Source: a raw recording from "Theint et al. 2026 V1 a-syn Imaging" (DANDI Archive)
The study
Lewy body dementias involve alpha-synuclein aggregates in cortical neurons and impaired visual perception. The authors injected primary visual cortex (V1) of Thy1-jRGECO1a mice with alpha-synuclein pre-formed fibrils, which seed aggregates, or a control solution, then imaged the mice awake through a cranial window over the following months.

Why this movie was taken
It is one of many recordings of spontaneous or visually evoked activity, not chosen for its content. Mouse 123, head-fixed, 7 months after injection (fibrils or control not stated); upper layers of V1, 111 µm deep. Two-photon imaging of jRGECO1a, which brightens in neurons and their processes when they fire; it does not report aggregates. Left: fluorescence. Right: the same field as dF/F against each pixel's 30th percentile, black 0% to white +60%; faint flickering grain is photon noise. By protocol, gratings in one of 8 directions drifted for 1 s, with 3 s of gray screen between; onsets and directions are not in the file. An excerpt of 59.6 s, 150 frames 0.4 s apart, each averaging 4 raw frames (10 Hz). Pixels 1.1 µm. Lateral motion was aligned; motion in depth remains, and bleaching was not corrected.

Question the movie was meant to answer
What activity do V1 neurons and their processes show while the mouse views gratings, and does alpha-synuclein pathology affect it?

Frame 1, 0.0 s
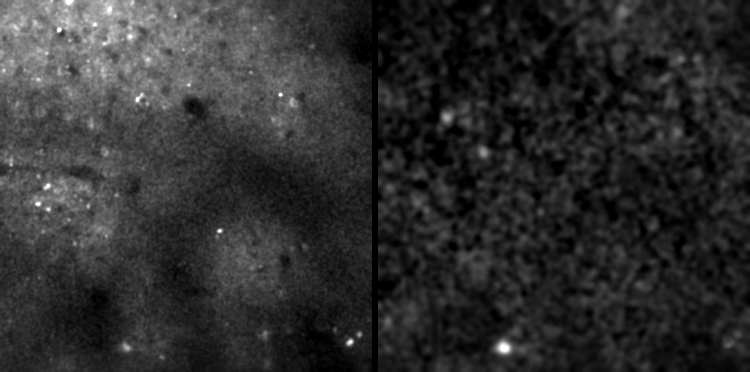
The tissue is the upper layers of mouse V1, where excitatory neurons send dendrites and axons into a dense neuropil. In Thy1 mice, a subset of pyramidal cells carries jRGECO1a. When such a cell fires, calcium enters through voltage-gated channels, binds the sensor and quickly brightens it; in other Thy1-jRGECO1a mice, under anaesthesia, the signal halves within about 0.1-0.2 s of the last response peak [PMC6181368]. Each 0.4 s frame therefore blends spikes together, and a signal lasting several frames needs continued firing. In healthy V1, a drifting grating drives the cells tuned to its direction, while running and arousal change the gain. Fibril-seeded alpha-synuclein could disturb this by harming synapses or altering excitability, but one mouse of unstated treatment cannot settle that.

At this moment a few cells are active in a neuropil that is itself modestly raised. One compact structure near the lower edge is strongly active, about 10 µm across and seen as a faint bright body in the fluorescence image, so it is probably a small soma or a soma cut off-centre; two weaker structures are active in the upper left. The whole field is about 7% above its resting level, which suggests weak shared input. Dark gaps are probably vessels, their shadows or unlabelled cells. The brightest puncta mostly stay silent, as expected of sensor trapped in lysosomes, which jRGECO1a is known to do [PMC4846379]. Whether a grating is on cannot be told.

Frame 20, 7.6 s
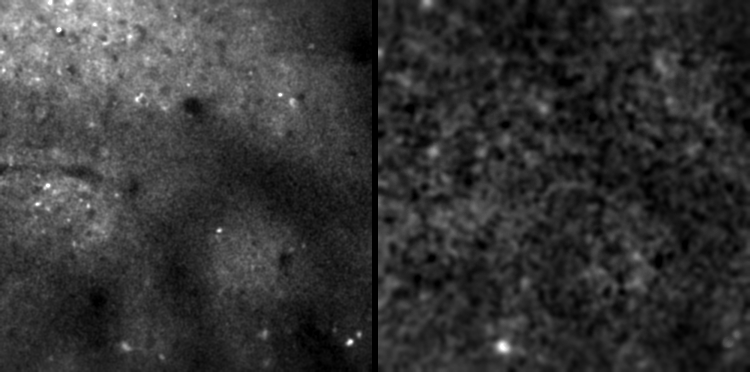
Local activity flares and fades over an initially quiet background, first in single cells and then in one patch of neuropil. An upper-left cell fires at 1.6 s. At 2.4 s a compact structure beside the curved dark vessel brightens with a thin oblique streak, probably a soma and its dendrite filling together. It is dim by 4.0 s and bright again at 5.2 s, now with a broad patch of neuropil below the vessel, about 20% above rest. Two further cells flare strongly as the patch persists, one near the upper tissue at 5.6 s and one above the vessel at 5.6-6.0 s. The local excess shrinks by 6.4-6.8 s and by 7.6 s is merging into a rise across the whole field. A rise spread over many fine processes for about 1.5 s fits shared synaptic drive calling up local dendrites, axons and a few cells; a grating or an arousal change could supply it.

The compact structure near the lower edge is bright at 0.0 s, silent from 1.6 to 3.2 s, moderately bright at 4.0-4.4 s, nearly silent at 5.2-6.0 s and bright again by 7.6 s. Spacing near 4 s fits the stimulus cycle, which makes visual drive a candidate. It is often silent while the vessel-side structure is active, but small bright puncta elsewhere stay steady, so a shift of focus is not needed to explain this.

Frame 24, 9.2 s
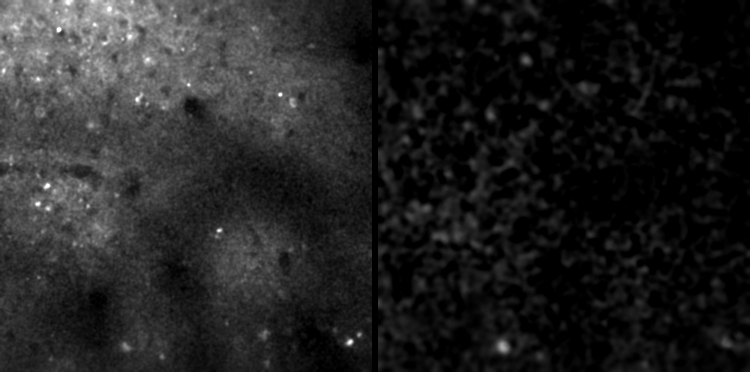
A brief wave of shared activity passes through the neuropil, and a few cells fire with it. The diffuse signal builds from 7.2 s and peaks at 8.0 s across the field, about 14% above rest, when two small structures near the curved vessel also brighten. A compact structure beside the round dark vessel rises through 8.0 s, peaks at 8.4 s, is weaker at 8.8 s and nearly gone by 9.2 s. It forms a ring in the fluorescence image, as expected of a pyramidal soma whose sensor is kept out of the nucleus. Nearby puncta hold steady as it rises, so spiking is the likely cause. Its peak one frame after the neuropil's would fit synaptic drive recruiting the cell, but one event cannot prove that order.

The lower-edge structure peaks at 8.0-8.4 s alongside these cells and together with the vessel-side one. It has now been active near 0, 4 and 8 s, and the field as a whole was also raised at 0.0 s, slightly at 4.0-4.4 s and strongly at 8.0 s. A grating every 4 s could drive both, although arousal may have strengthened this wave. Static puncta and the vessel change no more than usual as the wave falls, so the fall is probably mostly neural.

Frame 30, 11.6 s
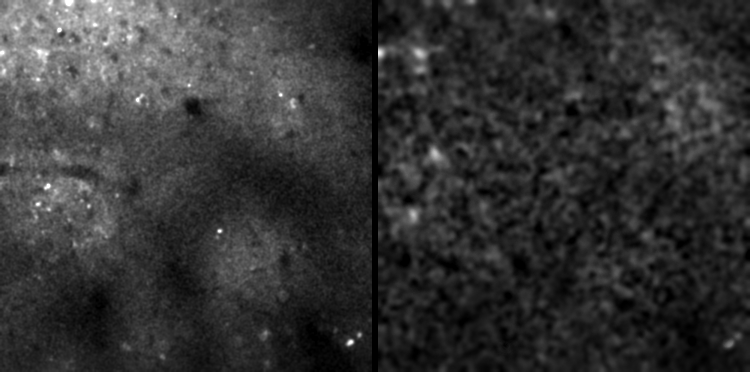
The network falls quiet after the shared wave, then the neuropil becomes active again with a different set of small structures. From 9.2 to 10.0 s, single compact structures brighten at different times: one fades, the cell near the round vessel flickers back at 9.6-10.0 s, and another appears below the upper-right puncta. Most last one to three frames, fitting brief, independent spiking in separate cells or dendrites rather than a common drive. Diffuse activity is again low at 10.8 s.

Diffuse signal starts to return at 11.2 s. By 11.6 s it spans the field, about 10% above rest, with a stronger patch of upper-right neuropil, a close pair in the upper left, and structures just above and below the curved vessel. Shared synaptic input probably recruits them. The roughly 3.6 s since the 8.0 s peak is near the 4 s stimulus cycle, but so few waves cannot establish locking.

The lower-edge structure is still silent at 11.6 s while the vessel-side structure is active, so it does not rise in step with the neuropil. Static puncta and the vessel give no sign of a focal jump here, so separate firing times are the simpler reading.

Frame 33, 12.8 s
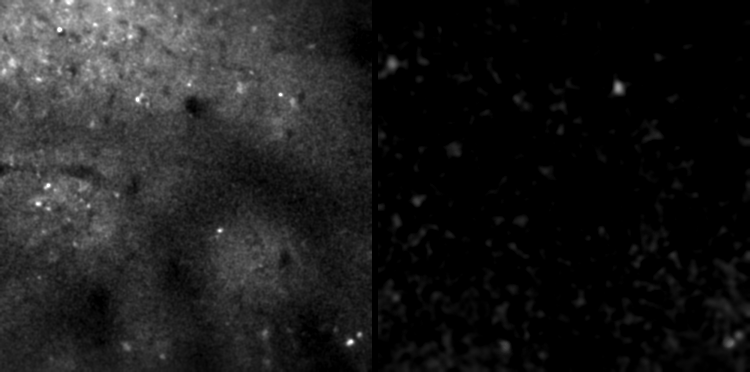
The shared neuropil activity lasts through 12.0 s, weakens by 12.4 s and is nearly gone at 12.8 s, while one cell outlasts it. That cell, a compact body between the round vessel and the upper-right puncta, appears at 12.4 s and is still active at 12.8 s as a body in the fluorescence image. Late spiking would explain this, as would the body moving into focus.

The lower-edge structure is absent at 11.6 s, moderately active at 12.0-12.4 s and faint at 12.8 s. The vessel-side structure is active at 12.0 and 12.4 s too, so the two overlap rather than replace each other. With its signals at 0.0, 4.0-4.4 and 7.6-8.4 s, the lower-edge structure now recurs about every 4 s, which strengthens the case for visual drive, though onsets are unknown. It again comes slightly after the neuropil peak.

The final drop leaves the field about 4% below its usual resting level. The static puncta lose some contrast at 12.4 s, a sign of slight movement, so a small change of depth may add to the fall in neural activity.

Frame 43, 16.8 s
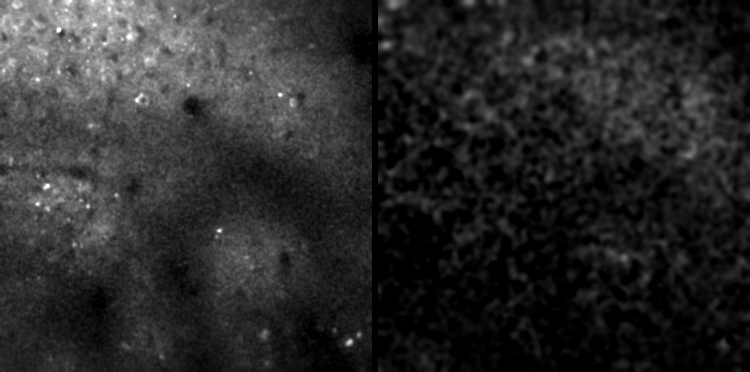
Individual cells fire while the surrounding neuropil stays quiet, and then shared activity returns, strongest in the upper-right tissue. The cell that outlasted the last wave is silent by 13.6 s, when two others are active. One, near the top edge, shows a ring in the fluorescence image, as expected of a soma. The other, beside the upper-right puncta, tapers into a tail, probably a soma and proximal dendrite filling with calcium together. The tapering cell falls low at 14.4 s and rises again at 15.2 s, so it probably fires repeated bursts.

The lower-edge structure builds slowly from 14.8 s, is active at 15.2-16.0 s and gone at 16.8 s. This fifth recurrence, again about 4 s after the last, strengthens the case for visual drive.

A weak diffuse signal accompanies it at 15.2-16.0 s, where the 4 s spacing would place it. By 16.8 s the upper-right neuropil rises well above the rest, as at 11.6 s, suggesting synaptic input that repeatedly recruits this region. This rise comes about a second after the lower-edge response, so it may have a different trigger. Puncta contrast shows the focal plane has been settling slowly since about 12.4 s. That may change which cells are in view, and could hold the field slightly low, but it is too gradual to explain the rise at 16.8 s.

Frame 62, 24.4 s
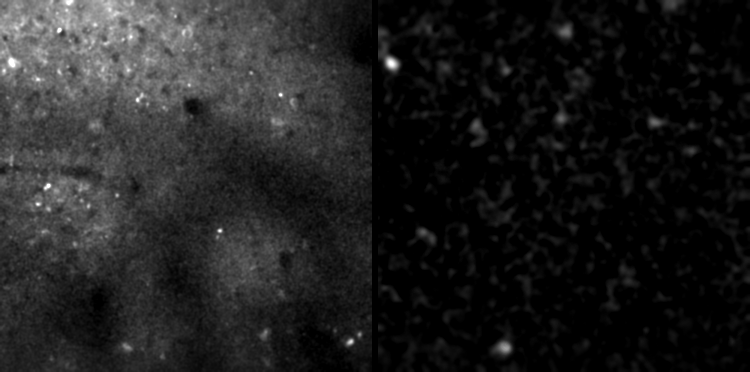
Activity passes from weak, shared neuropil signal to strong firing in a few cells. The tapering cell beside the upper-right puncta fires again at 16.8-17.2 s, and the upper-right neuropil fades by 18.0 s. A cell above the curved vessel is bright at 19.2 s, with thin beaded processes nearby, and active again at 23.2 s. Weak rises cross the field at about 19.2-20.0 and 23.6 s, spaced like the stimulus cycle.

The lower-edge structure peaks at 20.4 s and returns more weakly at 24.4 s, and is silent at 19.2, 22.0 and 23.2 s, so its rhythm of roughly 4 s continues. If gratings drive it, responding on every cycle while direction varies would suggest broad tuning or a response to onset or offset; the variable strength leaves room for some direction preference.

A cell in the upper tissue flares strongly for one to two frames at 20.0-20.4 s, together with the upper-left margin cell. The margin cell then falls, and becomes the strongest signal by 24.4 s, while the neuropil is near its lowest. Nearby puncta brighten little, so bursts of spikes are likelier than a general brightness change.

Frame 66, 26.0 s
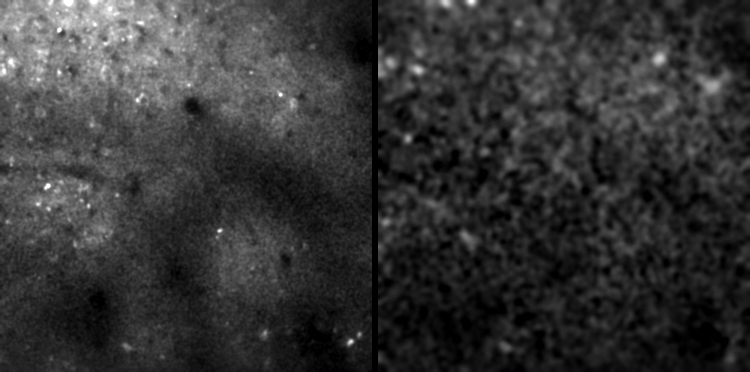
The network moves from persistent firing in a few cells to another shared neuropil wave. The upper-left margin cell stays strong from 24.4 to 25.6 s, while the surrounding tissue is nearly silent until 25.2 s. In other Thy1-jRGECO1a mice the signal halves within 0.2 s [PMC6181368], so repeated spiking probably keeps refilling this cell with calcium. A structure below the curved vessel is also active at 24.8-25.2 s. Diffuse signal returns at 25.6 s and spreads widely by 26.0 s, about 11% above rest and strongest in the upper-right neuropil, where two compact structures light up; others appear along the top edge and in the upper left.

The margin cell falls to about half at 26.0 s. Clearance after spiking slows would easily produce that within one 0.4 s frame, and static puncta and the vessel show no abrupt change of focus.

The lower-edge structure does not peak with this wave, and the wave falls about midway between the roughly 4 s rises. A response to grating onset is therefore less likely than a change of arousal or running, which can raise activity across V1, though behaviour is not shown.

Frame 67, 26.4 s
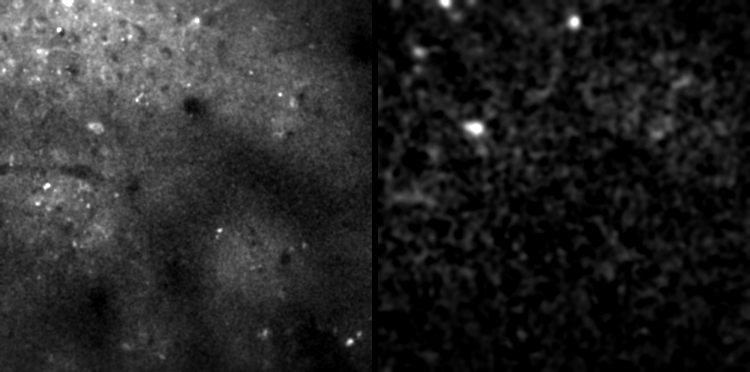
The shared neuropil wave ends abruptly, leaving a few compact structures as the strongest signals. The field falls from about 11% to 3% above rest within 0.4 s, with only faint traces in the upper-right neuropil, where the two compact structures have also faded. A fall this fast suits jRGECO1a in these mice once the synaptic drive stops. Meanwhile, a cell above the curved vessel goes from weak to the strongest signal, and another small structure appears near the top edge. The first is probably the cell active at 19.2 and 23.2 s, firing a burst again.

Both newcomers brighten as distinct bodies in the fluorescence image, as firing somata should. The curved vessel and the small static puncta hardly change across this step, so a jump in depth is unlikely and spiking is the simpler explanation for each. The cells' burst comes as the neuropil quietens. Late recruitment by the wave or independent firing could both produce this, and a single transition cannot say which; it does not show one group silencing another.

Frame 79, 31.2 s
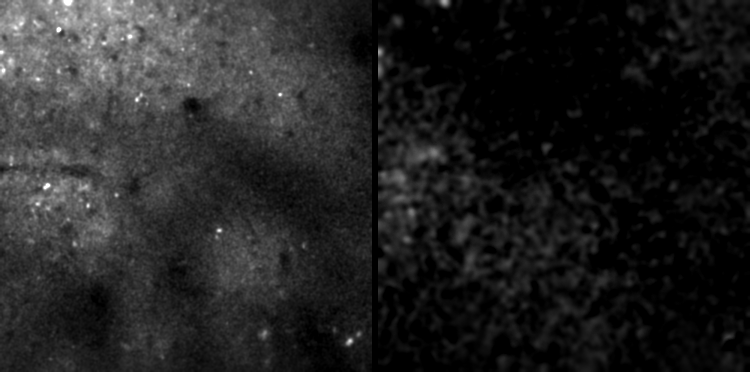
One cell and its dendrite probably fire together first, then shared activity rises and fades to near silence before part of the neuropil recovers. At 27.2 s a compact structure just above the curved vessel is strongly active, with a thin oblique process leading away from it. This resembles the pairing at 2.4 s, which supports a soma and dendrite of one cell filled by the same burst. By 28.0 s it is weaker, and a second structure by the vessel is active. Diffuse neuropil signal is highest at 27.6-28.0 s, about 4 s after the rise at 23.6 s.

The lower-edge structure is strong at 27.6-28.4 s and weaker at 28.8 s, continuing its roughly 4 s rhythm and so still favouring visual drive. At 28.4 s the vessel-side cell is strong at the same moment. The cell prominent at 26.4 s is weaker at 27.2 s, back at 28.8 s and fading after 29.6 s, suggesting repeated spiking.

By 30.4 s nearly all tissue is at or below baseline, about 8% under its resting level, then by 31.2 s neuropil around and below the vessel rises while upper tissue stays low. The bright puncta hold their brightness through the dip, so it is not an illumination change; a real lull in neuropil input is probable. Local synaptic input could then drive the regional recovery.

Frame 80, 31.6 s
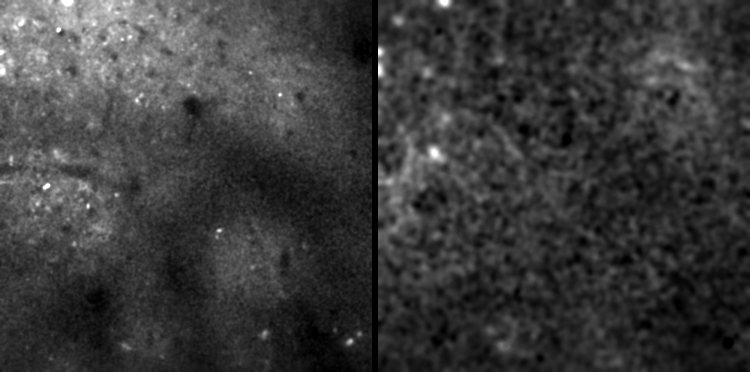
Shared activity returns across the field within one 0.4 s frame, and a few cells join it. The field jumps from resting level to about 13% above it, one of the two largest rises so far, and the upper tissue climbs from below baseline. It is strongest in the upper-right neuropil that also stood out at 11.6, 16.8 and 26.0 s, which supports synaptic input repeatedly recruiting this region. This wave comes about 4 s after the rise near 27.6 s and 20 s, or five cycles, after the one at 11.6 s, so grating drive is plausible for both. The waves at 16.8 and 26.0 s fall off that rhythm, so arousal or another input probably also engages the region.

The cell just above the curved vessel becomes strongly active, a faint thin process shows nearby, and structures at the upper-left margin brighten again. The lower-edge structure reappears weakly, close to when its rhythm predicts.

Spiking could brighten jRGECO1a this fast. In the upper tissue, part of the rise is recovery from the preceding dip, but static puncta and the vessel give no sign of a focal jump, and the localized upper-right excess is further evidence for real neuropil activity.

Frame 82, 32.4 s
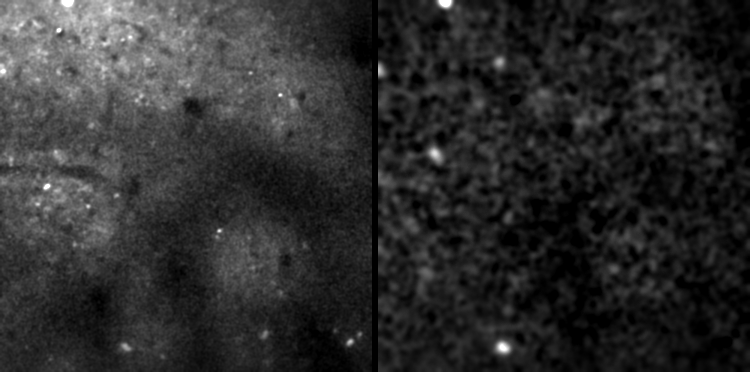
The shared neuropil activity decays over about 0.8 s while a few cells stay active. The upper-right neuropil is weaker and more diffuse at 32.0 s and nearly level with its surroundings by 32.4 s, so synaptic drive to this region has probably ebbed. The thin process near the vessel-side cell is already lost by 32.0 s, but the cell stays bright and dims only slightly. In other neurons, calcium clears faster from thin processes than from somata, which could explain this, though continued spiking of the cell probably contributes.

The lower-edge structure is strong at 32.0-32.4 s, about 4 s after its 28.0 s peak, which again favours visual drive. It peaks one frame after the neuropil and outlasts it, as a cell recruited by shared input and firing on would do. It rises while the vessel-side cell remains bright, as it also did at 8.0 and 28.4 s, so the two are not alternating in and out of focus. A small upper-left structure also appears at 32.0 s and persists, probably another cell or dendrite becoming active.

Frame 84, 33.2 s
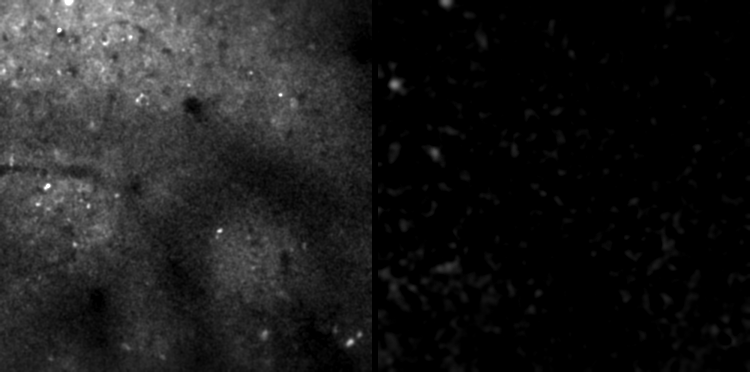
Shared activity dies away within 0.8 s, and the few cells still active fade after it. At 32.8 s diffuse neuropil signal is already lost from much of the upper-right tissue, and the lower-edge structure has dropped from strong to barely visible. The cell just above the curved vessel stays bright. Because jRGECO1a halves within about 0.2 s in other Thy1 mice, this cell probably went on spiking after the shared input had ebbed. By 33.2 s it is weak, the margin structure is gone, and another small structure just inside the margin has appeared, probably a different cell or dendrite.

The final drop takes the field about 4% below its resting level, as at 12.8 and 30.4 s. It again follows a shared rise, so it may be a brief lull in synaptic input after the wave. The vessel and the contrast of the static puncta do not change abruptly, which argues against a focal jump, although a small brightness or haemodynamic contribution cannot be excluded. The lower-edge structure's fall fits the end of its roughly 4 s response.

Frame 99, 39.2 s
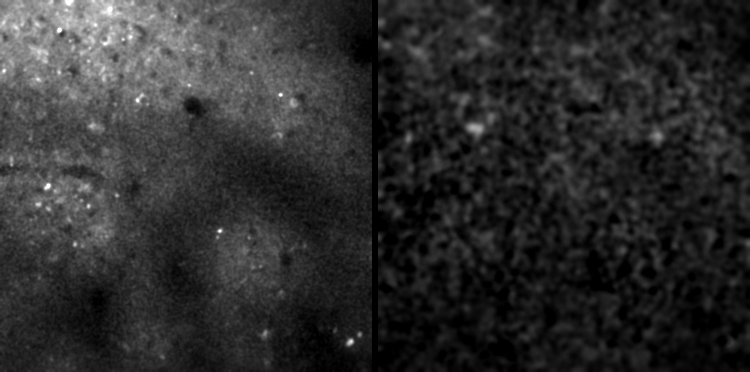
Individual cells fire at different times, on top of weak shared activity that returns with the stimulus rhythm. A modest field-wide rise spans 35.2-36.0 s, about 4 s after the wave at 31.6 s. The cell just above the curved vessel and another farther above it brighten at 35.2 s; the farther one is lost by 36.0 s, while the vessel-side cell dips and returns briefly at 36.4 s. The farther cell, probably the one active at 19.2, 23.2 and 26.4 s, is silent at 37.6 s but is the strongest signal from 38.0 to 38.8 s, when the neuropil is only weakly active. Its body stands out in the fluorescence image while nearby puncta barely change, so a sustained spike burst is likely. It weakens by 39.2 s, as firing slows.

The lower-edge structure is faint at 35.2 s, strong at 35.6-36.0 s and absent by 37.2 s, keeping its roughly 4 s rhythm. At 35.6 s it is bright together with the vessel-side cell.

From 38.8 s diffuse signal rises again, first in the upper tissue, with a small structure below the upper-right puncta active alongside it. By 39.2 s this is probably the start of renewed shared drive.

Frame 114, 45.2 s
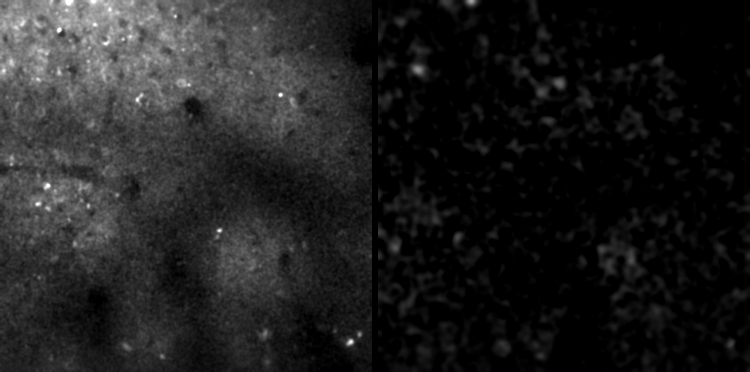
Shared activity rises twice and ebbs, then single cells fire in turn before the tissue drops toward baseline. At 39.6-40.0 s diffuse signal spans the field, about 12% above rest and two cycles after the wave at 31.6 s, as the cell just above the curved vessel, several small upper structures and the lower-edge structure brighten. A second rise at 41.2-41.6 s is concentrated in the upper tissue and falls off the 4 s rhythm, so local or arousal-related drive is likelier. With it, a cell below the vessel and one at the upper-left margin fire strongly at 41.6 s. The vessel-side cell weakens, is strong again at 42.0-43.2 s and fades by 44.0 s, suggesting further bursts. A faint oblique process beside it at 40.8 s again suggests its dendrite.

The lower-edge structure is strong at 39.6-40.8 s and next rises from 44.0 s to a peak at 44.8 s, keeping its rhythm of roughly 4 s. A weak field-wide rise accompanies this second response. The joint peak with the vessel-side cell at 40.0 s confirms that they can be active together.

Another upper-left cell, the one that fired at 24.4-25.6 s, flares at 44.0 s but is lost by 45.2 s. By then most tissue has sunk to baseline and only weak structures remain; static puncta show no jump in focus.

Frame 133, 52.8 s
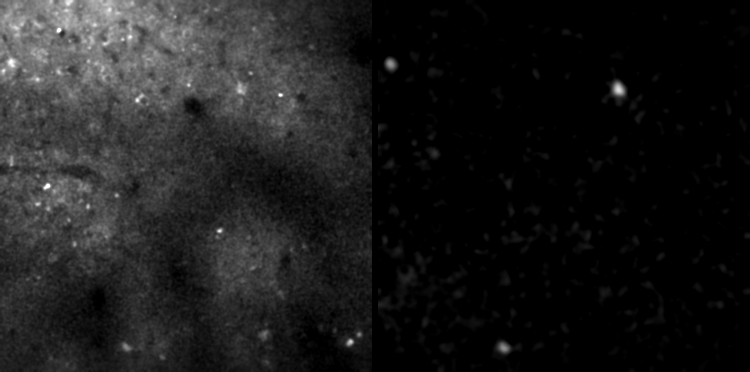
The network alternates between single-cell firing and two weak shared rises, ending with a few active structures in nearly silent tissue. The cell just above the curved vessel is strong at 46.0-46.4 s, when a thin process curving away from it lights up in the quiet tissue, probably its dendrite. It is weak at 47.6 s and active again at 50.0-50.4 s, suggesting separate bursts. A second upper-left cell fires at 45.6 s, and at 49.2 s a ring-shaped soma in the upper left becomes the strongest signal of the interval for about two frames, a burst with the neuropil nearly quiet.

The diffuse rises, at 47.6 and 51.6-52.0 s, are 4 s apart and in step with the earlier ones, so gratings probably drive both. The first is even and reaches into the vessel shadow, where out-of-focus fluorescence probably carries it; the second favours the upper right.

The lower-edge structure is strong from 47.6 to 48.4 s, fading by 48.8 s, and peaks again at 52.0 s, so its rhythm holds.

At 52.8 s an upper-left cell flares with the cell between the round vessel and the upper-right puncta, the one that outlasted the wave at 12.4-12.8 s. Their bodies stand out while nearby puncta hold steady, favouring spike bursts.

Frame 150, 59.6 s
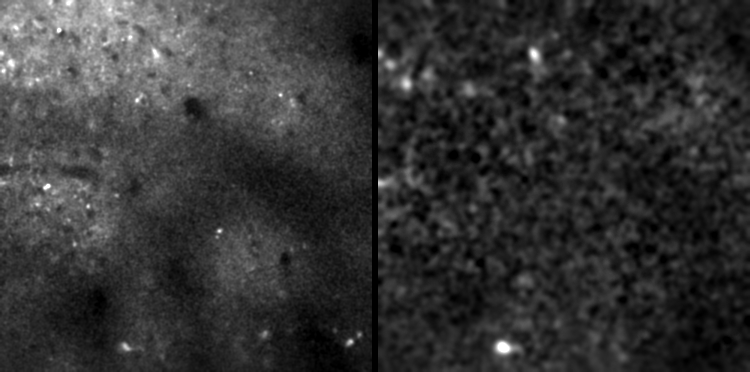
The network runs through staggered single-cell firing and a near-silent pause, then ends in another shared rise. An elongated cell in the upper tissue fires at 53.6 s. At 54.0 s it overlaps with the cell between the round vessel and the upper-right puncta, which had dipped and now bursts again. Both bodies stand out in the fluorescence image, so overlapping spike bursts are plausible. Both signals are largely lost by 55.2 s. At 55.2-56.0 s a weak rise crosses the field, and an upper-left cell flares at 55.6 s; the tissue is then nearly quiet until 59.2 s.

At 59.6 s the elongated cell is strong again, with several upper-left structures and faint upper-right neuropil, the region recruited in earlier waves. The field jumps to about 10% above rest, 4 s after the last rise, so shared, probably visual, synaptic drive is the likeliest cause.

The lower-edge structure is silent at 54.0 s, strong at 55.2-56.0 s, nearly absent at 58.4 s and strong at 59.6 s. Its roughly 4 s rhythm thus persists to the end, with the field rising alongside it. This makes visual drive very likely, though without grating directions or the treatment, neither tuning nor any synuclein effect can be judged.

